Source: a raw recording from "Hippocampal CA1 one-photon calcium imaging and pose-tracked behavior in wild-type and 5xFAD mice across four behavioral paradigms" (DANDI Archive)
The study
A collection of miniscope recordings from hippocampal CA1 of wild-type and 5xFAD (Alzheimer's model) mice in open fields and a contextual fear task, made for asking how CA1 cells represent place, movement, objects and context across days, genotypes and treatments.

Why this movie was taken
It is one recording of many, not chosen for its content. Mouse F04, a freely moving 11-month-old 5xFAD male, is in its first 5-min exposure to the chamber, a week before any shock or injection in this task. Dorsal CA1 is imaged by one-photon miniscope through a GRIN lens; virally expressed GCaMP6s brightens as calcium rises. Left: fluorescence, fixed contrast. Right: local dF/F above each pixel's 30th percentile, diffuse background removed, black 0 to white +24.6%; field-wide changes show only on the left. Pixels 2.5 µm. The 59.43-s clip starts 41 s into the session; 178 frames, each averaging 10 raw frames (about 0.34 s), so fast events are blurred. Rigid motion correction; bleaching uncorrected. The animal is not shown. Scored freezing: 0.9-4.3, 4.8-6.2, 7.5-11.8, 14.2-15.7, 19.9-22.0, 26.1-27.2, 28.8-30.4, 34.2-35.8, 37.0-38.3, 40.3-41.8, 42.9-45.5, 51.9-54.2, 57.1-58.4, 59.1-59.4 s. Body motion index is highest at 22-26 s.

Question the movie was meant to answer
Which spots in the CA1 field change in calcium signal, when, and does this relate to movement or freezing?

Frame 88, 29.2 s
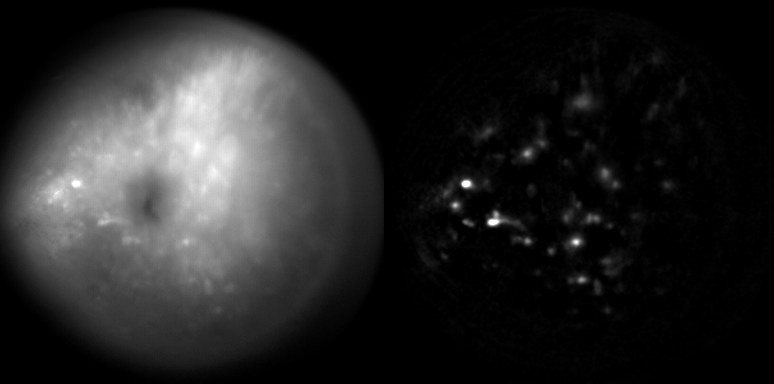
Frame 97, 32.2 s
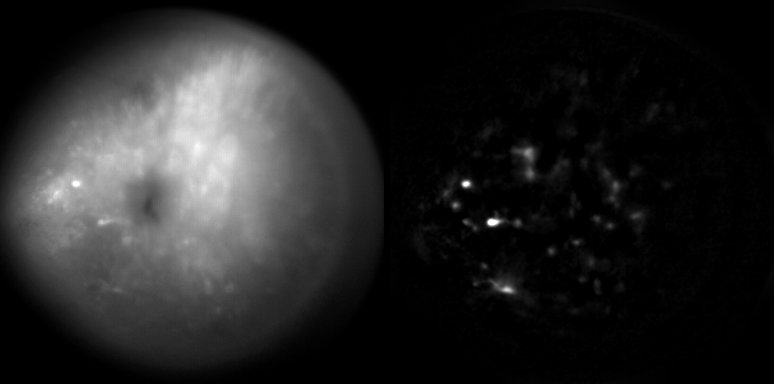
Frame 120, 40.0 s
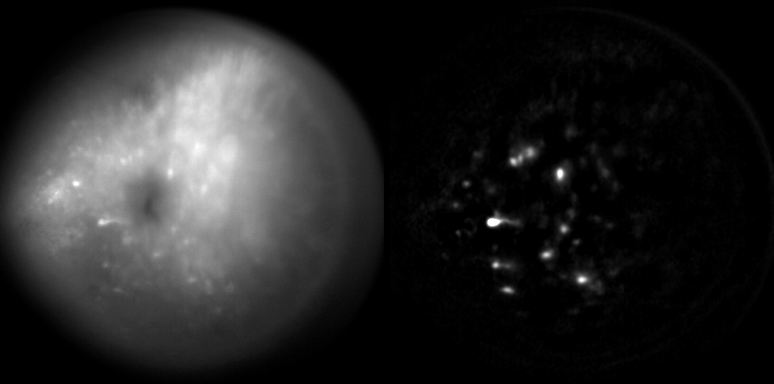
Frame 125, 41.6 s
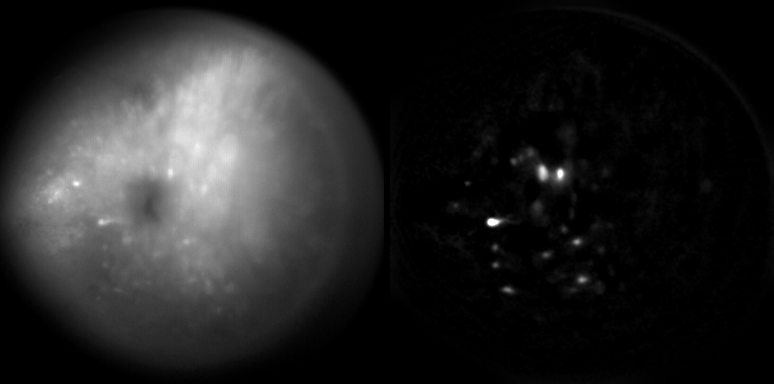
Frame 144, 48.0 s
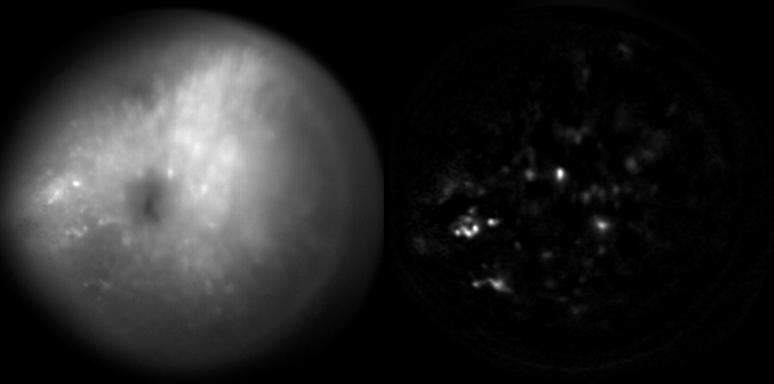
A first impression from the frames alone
The movement-linked recurring set seems to occur four times, beginning near 28.2-28.5 s. The notes count this set at 39.3-39.6, 48.7-49.0 and partly 55.7 s. In the close-ups, 28.5 s already shows the same far-below cell, signal at the site of the group above the patch, and the persistent cell just switching on. That gives four joint appearances, roughly 7-11 s apart, all starting between scored pauses. The cell beneath the persistent one is clear at about 40 and 49 s but not obvious at 28.5 s, so membership may have grown. The persistent cell's 33.6 s rise came without this set, so they are not locked together. Inference: repeated visits to one place, a repeated action, or an internally generated slow sequence in a newly entered chamber.

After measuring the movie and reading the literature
Same few hippocampal cells fire together repeatedly
In one minute of a mouse exploring a new chamber, two distant hippocampal cells lit up close together four times, joined by a fuller group on two or three of those occasions; such repeats occur in several of these recordings, and what triggers them could not be tested.

What cannot be tested comes first. Whether this set returns with a place, heading or act needs the animal's position, which is absent, and the clip covers one of five minutes. The cause below is inferred.

What is seen: the haloed far cell is silent except for four sharp rises at 27.96, 39.13, 48.62 and 55.58 s, with the same footprint each time. The persistent cell rises near all four, three times 0.5-0.8 s later and once 0.3 s earlier. Two cells above the dark patch, g2 and g4, rise strongly on three of four. At 28 s the signal there comes mainly from their neighbour g3, already bright since 25 s. The cell beneath joins two of four; it had fired earlier without the set and was absent at 55 s, so membership varies rather than grows. The "four joint appearances" thus hold for a pair, not for the set.

Is it more than chance? Within one second, four sources (three after merging neighbours) match at least three far-cell events, against 0.41 expected when each cell's and each frame's event counts are kept. This holds at every threshold and window tried (p at most 0.02). A rigid-shift test agrees in all settings but one (p=0.064). The far cell was chosen by eye, and by a stricter criterion it is not an exceptional hub.

Could processing have made it? Each frame averages ten raw frames, so rises separated by less than about a third of a second look simultaneous, and the order within the set is mostly unresolved. GCaMP6s decay adds overlap, but onsets were tested. One-photon imaging projects depth and scatter, so adjacent group members may share light; distant ones should not. The 30th-percentile baseline affects only the right panel; the left was measured. Residual shift is at most 0.2 px and field brightness does not change consistently. The excerpt limits the count to four events.

"Movement-linked" is not established. All four onsets avoid scored freezing, but chance does this 10-11.5 % of the time, and the most vigorous movement has none.

Recurrent distant pairs exceed a rate-keeping null in this movie (61 against 24) and three of five others, including one of two wild types; two show none. Nothing ties this to amyloid.

I infer shared tuning to something the mouse revisited (about 60 %). Nearest opened work: repetitive synchronous CA1 activity in a novel context (PMC6971911) and place fields present from the first visit (PMC8775446). What remains new is only this instance. I found no source paper, and the record does not report it.

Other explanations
1. Chance overlap plus selection by eye: about 0.12. Against: rate-keeping p at most 0.02 over nine settings. For: far was selected from 163 sources; one rigid-shift setting gives p=0.064; by a stricter two-way criterion it has 3 partners, against a null maximum averaging 4.2, and the movie's top anchor has 9.
2. General movement or arousal: about 0.12. For: 4 of 4 onsets in movement. Against: 10-11.5 % by chance; strongest motion and the gaps at 30.4-34.2, 35.8-37.0 and 41.8-42.9 s have no far event; population onset peaks lie elsewhere (25, 51 s), and the excess survives keeping each frame's population count.
3. Internally generated ordered sequence: about 0.08. For: g4's half-rise precedes far's by 0.20-0.24 s in 4 of 4, but this is below one 0.34 s frame, may reflect rise shape, and the 28 s case may be spill-over. Against: persistent cell reverses order; intervals irregular.
4. Imaging or processing artefact: about 0.03. Same footprints, at most 0.2 px residual shift, no common field-wide change.
5. Remainder, other or mixed causes: about 0.05.
Separately: membership growth is not supported (the cell beneath fired earlier and dropped out at 55.6 s). An amyloid cause is not supported, since one of two wild types (F53) shows the excess; with so few mice genotype is not tested.

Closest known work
Nearest opened: PMC6971911 (passages read). GRIN-lens CA1 imaging in freely moving mice; repetitive synchronous population activity in a novel context, by correlation matrix and NMF ensembles. Same: recurring co-active CA1 groups in a new context. Differs: wild-type and Pcdh-beta mutant mice, group-level statistics. Left as new: only this instance in one 5xFAD mouse; no new principle.
PMC8775446 (passages and most Results read): miniscope CA1 place cells in mice freely exploring a new circular track; 25.1 % of fields present at first attendance, 23.1 % within the first minute. Same: cells that start and recur soon after entry. Differs: young C57 mice, position known, co-active sets not studied.
PMC12405281 (passages read): one-photon imaging in 5xFAD during fear conditioning with network-spike measures. Differs: population bursts, not a recurring set.
PMC9793868 (abstract opening only): CA1 ensembles in context pre-exposure with sevoflurane; not opened.
PMC7359370 (abstract opening only): correlated ventral CA1 ensembles at fear retrieval; not opened.

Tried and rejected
Right-panel traces alone (persistent cell clips at 255). First source extraction ran out of memory. First chance test used independent shifts, which ignore population bursts (p=0.004); replaced by rate-keeping and rigid-shift nulls. A joint test on five hand-picked members (14 of 20 matches, maximum 8 at other shifts) is inflated by selection and not relied on. Freeze-gap midpoint timing: post hoc, flat across sources. Fixed period: 11.2, 9.5, 7.0 s. Cross-session identity: alignment r=0.53. Far as an exceptional hub: no.

